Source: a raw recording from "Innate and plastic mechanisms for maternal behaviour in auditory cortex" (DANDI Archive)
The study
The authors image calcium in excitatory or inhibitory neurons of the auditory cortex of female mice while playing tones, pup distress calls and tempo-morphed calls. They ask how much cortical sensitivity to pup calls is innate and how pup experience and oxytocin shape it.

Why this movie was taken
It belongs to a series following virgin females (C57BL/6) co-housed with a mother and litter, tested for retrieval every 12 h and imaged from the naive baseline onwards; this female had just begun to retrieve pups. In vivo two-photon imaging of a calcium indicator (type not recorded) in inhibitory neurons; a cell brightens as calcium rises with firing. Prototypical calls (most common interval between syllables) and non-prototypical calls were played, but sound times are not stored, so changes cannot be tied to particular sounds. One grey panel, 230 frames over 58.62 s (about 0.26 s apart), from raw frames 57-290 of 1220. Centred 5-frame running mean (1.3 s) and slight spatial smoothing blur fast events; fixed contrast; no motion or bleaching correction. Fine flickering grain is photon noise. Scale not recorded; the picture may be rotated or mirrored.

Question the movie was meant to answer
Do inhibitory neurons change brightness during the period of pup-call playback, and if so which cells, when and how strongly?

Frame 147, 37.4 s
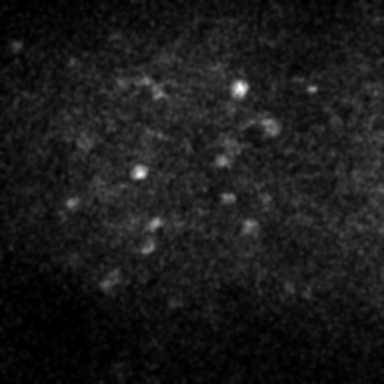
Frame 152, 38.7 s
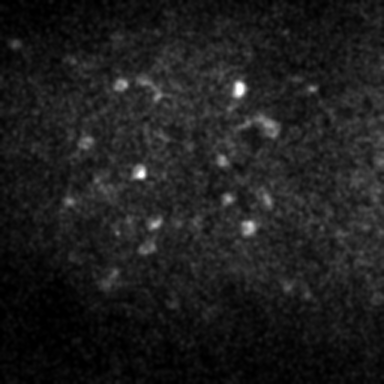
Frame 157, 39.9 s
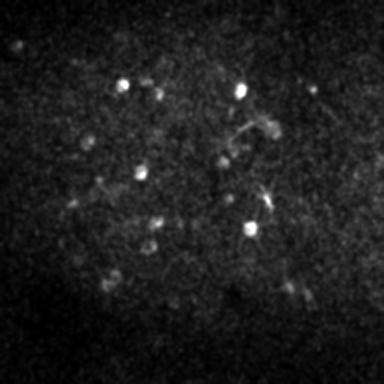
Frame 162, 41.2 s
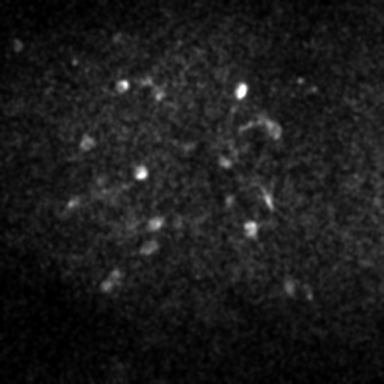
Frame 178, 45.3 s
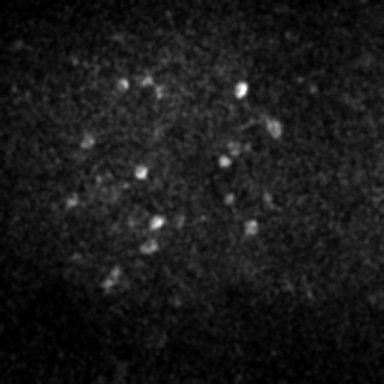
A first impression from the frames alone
Three separated inhibitory structures brighten together about 1-2 s after a tissue jolt, then fade together. Seen: after the sideways jolt near 37.4 s, the leftmost upper-group cell goes from a smudge to near saturation, a branched dendrite lights up, and the lower-right soma saturates by 39.9 s. All three are lower by 43.5 s, while the left and upper bright somata change little and the small soma below the touching pair dims. The first two were dim at 26-29 s, when the large ring cell's process suggested a similar depth. Known: movement and arousal can change interneuron activity. Inference: a selective subset may have shared a movement-related, arousal or sound input. Against this, the slice was still settling and the saturated soma is hard to quantify.

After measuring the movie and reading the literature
Scattered inhibitory structures brighten together after tissue jolt
About a second after a small jolt of the tissue, 7 of 22 measured inhibitory cells and branches in a mouse's auditory cortex brightened together; part of that set brightened together again in two bursts a day later, but the cause is untested and the three structures first picked out do not form a fixed group.

The tests that matter most are missing or mixed. No z-stack, calcium-independent channel, sound times or behaviour exist here, so the cause is untested. One new depth check went against my first reading: in the next-day movie the tissue pattern changes during the bursts.

What is seen is secure. After registration and background subtraction, the leftmost upper-left cell rises from 224 to 750 raw units, a branched dendrite from 119 to 405 and the lower-right soma from 431 to 839. All reach half-rise at 38.7 s, about a second after a 3.8-pixel jolt. Both somata are partly clipped. They fade unequally. In all, 7 of 22 measured regions rise and two fall; 60 random discs change by at most 27 units. The right background rises too, with a first peak at 35.8 s, before the jolt, so activity did not simply begin with the movement.

Averaging over 1.3 s could make separate onsets look simultaneous, and mixes moved with unmoved frames near the jolt, but would not by itself make selected cells brighten for about two seconds.

In the main movie a large focus change looks unlikely: at matched sideways offset the dendrite is dim at other times, and the masked tissue pattern correlates 0.93-0.94 with neighbouring blocks.

A movie of the same field a day later, during tones, has two dendrite events. One lower-right object peaks in both, the other in one; the upper-left cell and lower-right soma in neither. The named trio therefore does not recur. The dendrite's correlations with the lower-right objects (0.81, 0.74) exceed every random disc (maximum 0.59); those with the dot and ring process (0.61, 0.60) barely do. During both bursts the tissue pattern matches other blocks less well (0.76-0.84) than they match each other (0.86-0.93). Processes lighting up, visible in checks, or a depth shift could explain that. The first burst also followed a movement by about 3 s.

A movement trigger is not established: the other large jolt recruited different objects, and movement clearly precedes background rises in only one of five movies. Only 1 of 9 background peaks in the main movie and 2 of 10 next day include the dendrite.

The nearest paper I opened, PMC10216262, reports mixed up and down changes of single cells with arousal in auditory cortex. What remains here is one described event with partial recurrence. The source paper could not be opened; its record and abstract say nothing of it. I judge it a patchy network burst, about 65% likely, of modest interest.

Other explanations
1. Focus shift revealing brighter structures, about 25% as main cause (raised from 15%). For: recent jolt, tissue settling, no z-stack, and the altered tissue pattern in both next-day bursts. Against, in the main movie: pattern correlation 0.93-0.94, dim dendrite at matched sideways offset, one-sided background rise.
2. A pup call that also startled the mouse. Not testable without sound times. The dendrite and part of its group also co-brighten during tones, so call-specific drive is not needed.
3. Movement drives a selective subset. Two jolts of about 3.5 px recruit different objects. Movement-background coupling is 0.45 at +1.5 s in the main movie (p below 0.01), but 0.35 at -0.5 s, 0.27 at +1.3 s, 0.60 at -1.3 s and 0.19 at -0.3 s in the others (p 0.16, 0.18, below 0.01, 0.42). The next-day burst at 6.9 s did follow a 2.8 px movement at 4.1 s; the one at 53 s followed none detected.
4. Chance overlap. Plausible for upper-left cell and lower-right soma; unlikely for all 7.
5. Dendrite and lower-right objects are parts of one cell. Not excluded; synchrony would then be trivial.
6. Background leakage. The next-day correlations of the dot (0.61), ring process (0.60) and right upper-left cell (0.67) barely exceed the best random disc (0.59) and drop to 0.38, 0.37 and 0.48 after removing background.
7. Saturation or photon noise: rejected for the three named structures (5.5-23 SD).

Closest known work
Nearest: PMC10216262 (opened, passages): two-photon imaging of somatostatin (SOM) and non-SOM neurons in mouse auditory cortex; individual cells go up or down at transitions to high arousal. Same: mixed, cell-specific changes. Differs: pupil and running measured, many cells, dendrites excluded. What is left as new is only a description: one event in which a dendrite and several somata co-brighten, with partial recurrence next day.
- PMC13326863 (opened, passages): spontaneous and sound-evoked whisking in auditory cortex; the abstract reports subtle whole-body twitches. Differs: excitatory cells in the two-photon part, face filmed.
- PMC8058405 (opened, passages): running raises spontaneous firing on average, with heterogeneous single cells. Electrodes, sustained running.
- PMC6751373 (opened, passages): heterogeneous effects of movement on firing. Electrodes.
- PMC6428725 (opened, passages): interneuron dendrite calcium signals are larger during locomotion and often synchronous with the soma. Hippocampus.
- PMC7318612 (abstract only): axial motion artefacts in multiphoton imaging; basis of rival 1.

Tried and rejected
- A fixed trio: 0 of 2 next-day dendrite events; correlations vanish outside the main event.
- A repeatable movement trigger: the 24.6 s jolt and the next-day 19.5 s movement do not reproduce the pattern.
- My earlier statement that the next-day bursts came without a jolt just before: withdrawn for 6.9 s (2.8 px movement at 4.1 s).
- My earlier inclusion of the ring process and dot in the recurrent group: narrowed, because the process has no next-day peak at threshold and the dot is close to the random-disc control.
- Focus change as sole cause: disfavoured in the main movie, not excluded next day.
- rec_15980788 (same mouse and stage) is a different field, so the structures cannot be tested there.
- Spearman correlation of event amplitudes across days (0.69) is not relied on: the next-day event was chosen by its dendrite peak and ROIs are not independent.
- Processing: the 5-frame mean and smoothing widen events and can make separate onsets look simultaneous within 1.3 s, and mix moved and unmoved frames near the jolt; the excerpt (raw frames 57-290 of 1220) limits event counts. They could not by themselves create a rise of about 2 s in 7 ROIs and not their neighbours.
- First registration script failed, redone.

